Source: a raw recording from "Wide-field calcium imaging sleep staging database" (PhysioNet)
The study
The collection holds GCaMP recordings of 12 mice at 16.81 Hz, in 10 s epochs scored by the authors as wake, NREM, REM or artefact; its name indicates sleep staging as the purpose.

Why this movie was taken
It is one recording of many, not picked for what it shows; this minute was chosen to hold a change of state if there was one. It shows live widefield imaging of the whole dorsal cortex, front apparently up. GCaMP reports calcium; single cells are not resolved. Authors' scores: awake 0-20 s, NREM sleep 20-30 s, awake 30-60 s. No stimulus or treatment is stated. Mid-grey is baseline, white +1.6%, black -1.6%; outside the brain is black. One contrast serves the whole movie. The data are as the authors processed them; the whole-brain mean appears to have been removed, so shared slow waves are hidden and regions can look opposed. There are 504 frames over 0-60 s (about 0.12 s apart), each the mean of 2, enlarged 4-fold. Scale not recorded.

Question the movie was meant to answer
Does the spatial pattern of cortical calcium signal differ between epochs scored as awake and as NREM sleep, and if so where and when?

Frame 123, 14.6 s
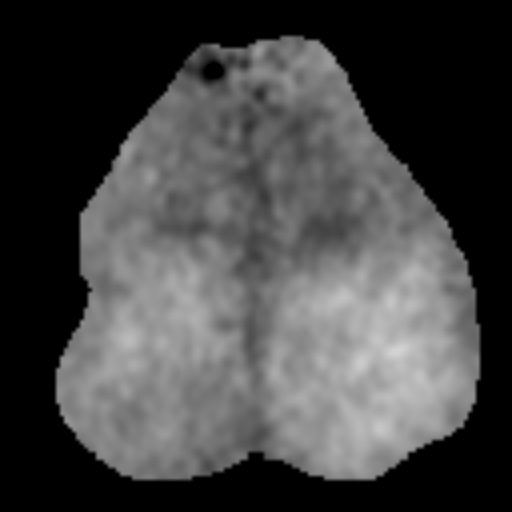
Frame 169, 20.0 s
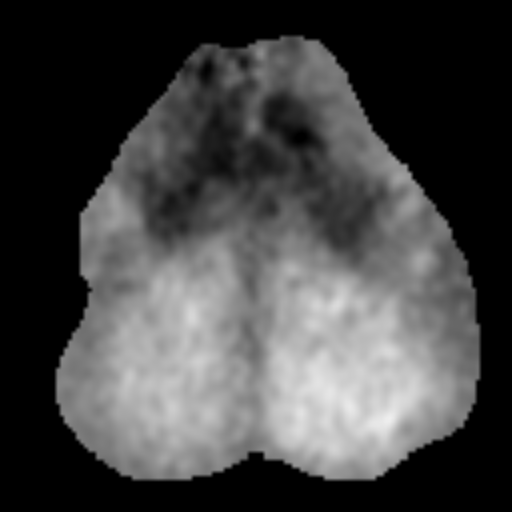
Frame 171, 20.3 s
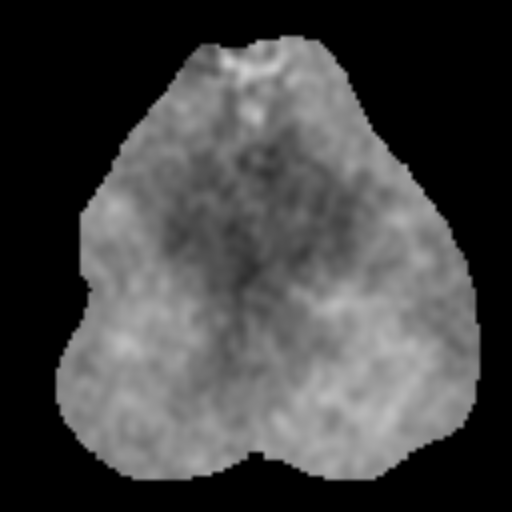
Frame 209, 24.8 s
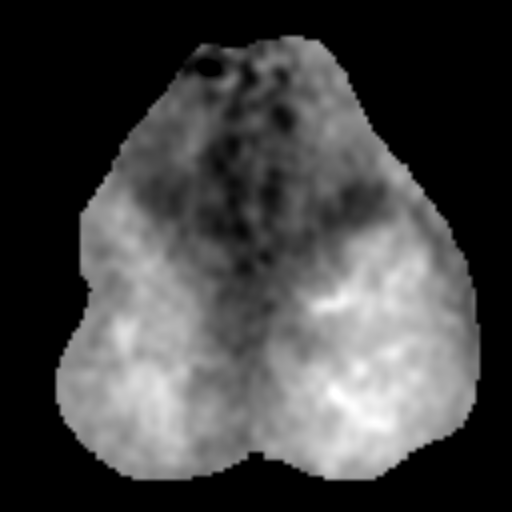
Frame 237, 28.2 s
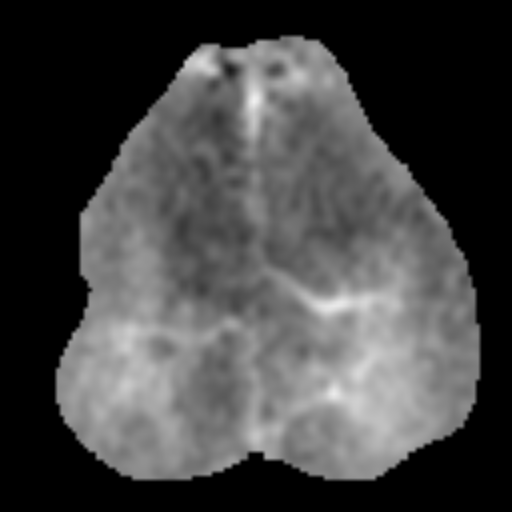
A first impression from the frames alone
A narrow, fixed sensorimotor arc bridges scored wake and NREM and may mark the drowsy-to-sleep period better than the front-back split. Seen: a thin paired low band lies at much the same place at 15.4, 17.1 and 18.7 s (scored wake) and at 22.2, 24.8 and 25.6 s (scored NREM). At 15.4, 17.1 and 22.2 s cortex in front of it is near or above baseline, so the layout is high-low-high rather than a simple front-back split. It is interrupted by the different frontal low at 20.0 s and then returns. In the sheets I do not see the same thin arc before about 14 s or after about 30 s; lows at 33.6-34.1 and 44.4 s are broader and farther forward. Inference: one sensorimotor strip loses drive first as arousal falls, or it is the node of a standing pattern, or a vascular border zone. If the arc is specific, the conclusion that the NREM pattern also occurs in ordinary wake is partly a result of using a front-back index.

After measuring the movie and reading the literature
A sensorimotor arc dims in some drowsy spells
In one mouse, a thin curved strip of sensorimotor cortex fell below its surroundings in two of five sleep-scored epochs and one of nineteen wake-scored ones, so it is a real pattern but not a dependable or better marker of falling asleep than the front-back difference.

What cannot be tested comes first: there is no EEG, EMG, pupil, body video or haemoglobin signal here, so drowsiness and neural origin are inferred. Everything below concerns one mouse, Ms5.

The first reader saw a thin curved sensorimotor strip go low around a scored wake-to-NREM change while tissue in front stayed higher. That is correct. In 75 of 117 frames of 14-28 s the strip lies below both flanks in both hemispheres, against 13 of 344 frames outside. It averages -0.52%, against -0.22% in front and +0.03% behind, and survives in low-vessel pixels. Strict high-low-high is rare, and the later frames are broader lows. It returns briefly at 45 s.

The same curve, drawn only on this movie, works in Ms5_fc1: 34 of 80 frames during its NREM epoch and 2 of 404 elsewhere. That is the strongest evidence that the pattern is real and fixed.

As a marker it fails. It fills 2 of 5 NREM epochs and 1 of 19 wake epochs (Fisher p 0.10, epochs not independent, movies picked to hold state changes). The three NREM epochs of Ms5_fc8 and Ms5_fc2 lack it altogether. Where present it discriminates no better than the front-back index (AUC 0.90 and 0.89 here, 0.95 and 0.98 in fc1), the two correlate at about 0.9, and little is left once front-back is regressed out. Nor does the strip clearly fail first.

The likeliest account, at about even odds, is that the arc is the rear part of a sensorimotor region that is relatively bright in active wake and dim in some quiet spells, standing out when the cortex ahead is less depressed. Band and front move together (r 0.82). The account is incomplete: five modes from arc-free data rebuild most of the map but between a quarter and nine tenths of the notch. Nearest in print is PMC9653484, with motor cortex most active in wake and fluctuating sensorimotor-low patterns; it also reports somatosensory cortex more active in NREM, which does not fit. What is left as new is only the shape.

A vascular share is a live rival. Arc and vessel contrast correlate at 0.76 (0.1-0.3 Hz), and vessel contrast alone separates this movie's NREM epoch slightly better than the arc does (0.93). Lags do not settle it. Mean removal fixes the sign of each region; pixel-wise regression could add to the notch. An apparent fast bilateral component failed its shifted-template control and is withdrawn.

The observation stands; its superiority as a sleep marker does not. The dataset's paper was not found.

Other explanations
(a) Residual blood-volume signal, alone or mixed in (about 30%). For: the left arc follows a right-hemisphere vessel's contrast: fc9 r 0.92 below 0.1 Hz (null SD 0.44, weak), 0.76 at 0.1-0.3 Hz (null SD 0.19), 0.37 at 0.3-0.8 Hz; fc1 0.89, 0.68, 0.54; fc2 0.78, 0.47, 0.60. Vessel contrast alone separates NREM in fc9 with AUC 0.93, better than the arc's 0.90, and removing it drops the arc to 0.53 (fc1: vessel 0.89, arc after removal 0.86). Timing does not rule it out: cross-correlation peaks at 0 s (fc9, fc2), vessel 0.36 s later (fc1) and 1.1 s earlier (fc8); by half-rise the vessel is 0.5-1.3 s after the arc. Against: the arc does not follow a visible vessel line and survives in low-vessel pixels; fc8 has no link at 0.1-0.8 Hz. The vessel may itself just follow arousal.
(b) Projection and processing (about 12% as the whole cause). Subtracting one number per frame sets the sign of each region but cannot carve a local notch; pixel-wise global regression could. Pairwise frame averaging does not make it (single movie frames show it). The excerpt was chosen to hold a state change, so 2 of 5 cannot be read as a frequency. Depth mixing in widefield is untested.
(c) Sleep-onset strip better than front-back (under 5%). Frame AUC arc versus front-back: fc9 0.90/0.89, fc1 0.95/0.98, fc8 0.58/0.35, fc2 0.45/0.58; 24 epochs 0.75/0.71. After regressing out front-back, arc AUC 0.62, 0.57, 0.64, 0.37. Epoch count 2/5 against 1/19, Fisher p 0.10, epochs not independent.
(d) Standing-wave node: the band itself moves most, so a node is unlikely (inference). (e) Noise: rejected.

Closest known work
Nearest: PMC9653484 (opened in passages), mesoscale calcium imaging across mouse sleep and wake with global-signal removal. Same: motor cortex relatively most active in wake; sensorimotor-low/occipital-high patterns come and go, in about 1:1.1 ratio with the opposite in NREM and 1:3.2 in wake; active and quiet wake differ (text points to Supplementary Fig. 5; Fig. 5 caption says NREM pattern maps are shown; neither seen). Differs: tied to REM and NREM-to-REM passage; somatosensory cortex more active in NREM, which does not match a somatosensory low; no narrow arc in the passages read. Left as new: only the arc shape of the low in two episodes of one mouse.
PMC5648115 (opened in passages): Culver lab GCaMP, haemoglobin-corrected and global-regressed, awake and anaesthetised; front-back delta structure under anaesthesia. No natural sleep, no arc in the passages read.
PMC11116703 (opened in passages): sensory and motor components more prominent awake; no natural sleep, no arc in the passages read.
PMC7758068 (abstract only): large blood-volume rises in mouse NREM; supports the haemodynamic rival.

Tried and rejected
Withdrawn after a control: fast (>0.8 Hz) left-right notch correlation of 0.32-0.53 had suggested a bilateral neural part specific to the strip. The same measure with the template shifted in y gives similar values (fc9 0.29-0.58 for shifts of -10 to +20 px against 0.37 unshifted; fc1 0.26-0.45 against 0.40), so it says nothing about this strip.
Delta-like power (1-3.8 Hz, spatially varying part) as a sleep measure: AUC 0.56, 0.17, 0.79, 0.90 for fc9, fc8, fc2, fc1; unusable once the global mean is gone.
Shifted-template search (best of 45 shifts up to 12 px) hits 15 of 60 s in fc9, 5 in fc1, 3 in fc8, 4 in fc2, 5 in Ms10, 1 in Ms9: a few chance-like hits occur anywhere, so fc1's fixed-position result carries the weight, not its shifted count.
Ms9 and Ms10 were not registered (mask overlap 0.70 and 0.79), so absence there is weak. Ms10's 0-3 s hits come from a speckled fading patch in scored wake that looks like an optical defect; I cannot prove that.

